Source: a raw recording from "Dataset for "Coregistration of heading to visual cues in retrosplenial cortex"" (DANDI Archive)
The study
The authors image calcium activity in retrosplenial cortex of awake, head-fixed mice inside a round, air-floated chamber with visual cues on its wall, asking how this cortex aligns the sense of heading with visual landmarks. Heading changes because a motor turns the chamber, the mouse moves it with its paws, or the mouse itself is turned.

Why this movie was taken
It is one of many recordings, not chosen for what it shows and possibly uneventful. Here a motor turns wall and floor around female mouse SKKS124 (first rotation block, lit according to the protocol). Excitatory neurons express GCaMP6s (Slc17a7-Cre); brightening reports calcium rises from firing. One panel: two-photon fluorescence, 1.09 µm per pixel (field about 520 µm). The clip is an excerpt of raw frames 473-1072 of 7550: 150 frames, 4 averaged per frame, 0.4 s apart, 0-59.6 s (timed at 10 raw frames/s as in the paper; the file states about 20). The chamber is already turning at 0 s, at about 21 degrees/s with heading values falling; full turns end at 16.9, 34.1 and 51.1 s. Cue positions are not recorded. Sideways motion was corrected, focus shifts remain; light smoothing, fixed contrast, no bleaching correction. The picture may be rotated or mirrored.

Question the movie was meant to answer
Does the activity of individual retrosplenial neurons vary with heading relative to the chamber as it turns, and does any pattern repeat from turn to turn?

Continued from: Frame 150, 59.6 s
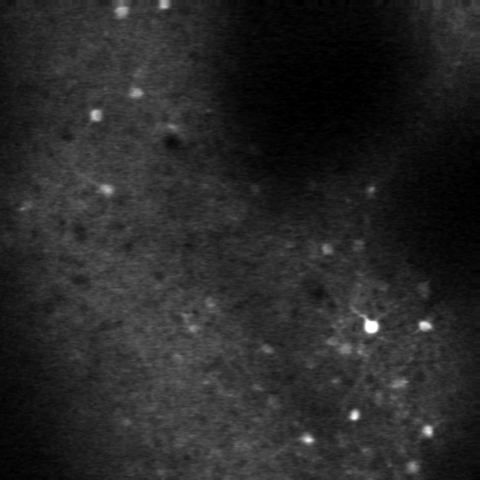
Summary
Retrosplenial excitatory neurons report firing through GCaMP6s calcium signal. In other work, this cortex receives head-direction input from the anterior thalamus and connects with visual areas, and about 12% of its recorded units were head-direction cells in freely moving mice (PMC10932540). Here the chamber makes about three and a half turns around a fixed head.

Signal is concentrated in a sparse set of somata. Several individual rises outlast or escape depth changes and probably are firing. The neuron 115 µm from the saturated one climbs at 1.2-2.8 s and again at 17.2-18.8 s; the 190 µm cell rises at 23.6-25.2 s and stays raised for about 9 s. Somata 45 and 125 µm away show a burst and decay at 25-28 s; the cell 60 µm from the second branched neuron does so at 44-49 s; and the cell 80 µm from that neuron rises at 17, 52 and 58 s.

Most population-wide changes look like tissue moving through focus. Dendrites exchange as distant somata brighten and dim together, with jumps near 7.6, 12.4, 22.4, 36.4, 42.8-43.2, 50.0 and 59.6 s. Between jumps the tissue relaxes slowly, along a similar course each time. The largest excursions are at 23.6, 36.8, 43.2 and 50.0 s.

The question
Individual neurons vary strongly, but no pattern repeats reliably from turn to turn. The 115 µm neuron comes closest: it brightens within about 30 degrees of the same heading on the first two turns, fails on the third at a similar tissue depth, and rises weakly, some 50 degrees off at most, on the fourth. The 80 µm cell rises at nearly the same heading at 17 and 52 s, but skips the third turn's start and fires hardest about 120 degrees later, at 58 s. The 190 and 60 µm cells each fire strongly on one turn only. The 170 µm cell is bright for long stretches covering most headings.

Comparing 107 somata across turns, after allowing for the recurring depth states, yields no more heading matches than turns shifted at random; the 115 µm neuron ranks near the top but would be expected by chance among so many. The same comparison recovers only about half of simulated tuned cells, so modest tuning is not excluded. Few turns, unrecorded cues and depth movement limit every test.

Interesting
1. The 115 µm neuron answers the first two turns and then largely stops. This could be an adapting or unreliable heading response, or chance. Confidence is moderate that its two rises are firing and low that they are tuned. More turns, shifted cues and darkness would test it.

2. Similar depth jumps recur at irregular intervals, scattered over headings, each followed by slow relaxation. Posture changes or paw movements could drive them. The field brightens with each, so a shared burst of activity may be mixed in; in another recording of this mouse, moving the chamber itself in a different plane, field brightness rose with floor speed (correlation about 0.6) and few such jumps occurred. I am fairly confident of depth movement, but only guessing at behaviour. Body video, a z-stack and imaging without rotation would test it.

3. Four somata rise within about 3 s at 23.6-26.4 s, just after the large excursion, while the neuropil is raised. Movement or arousal could recruit them together; their staggered onsets could instead reflect different inputs. Confidence is low. Pupil and paw tracking with fast multi-plane imaging would separate these.

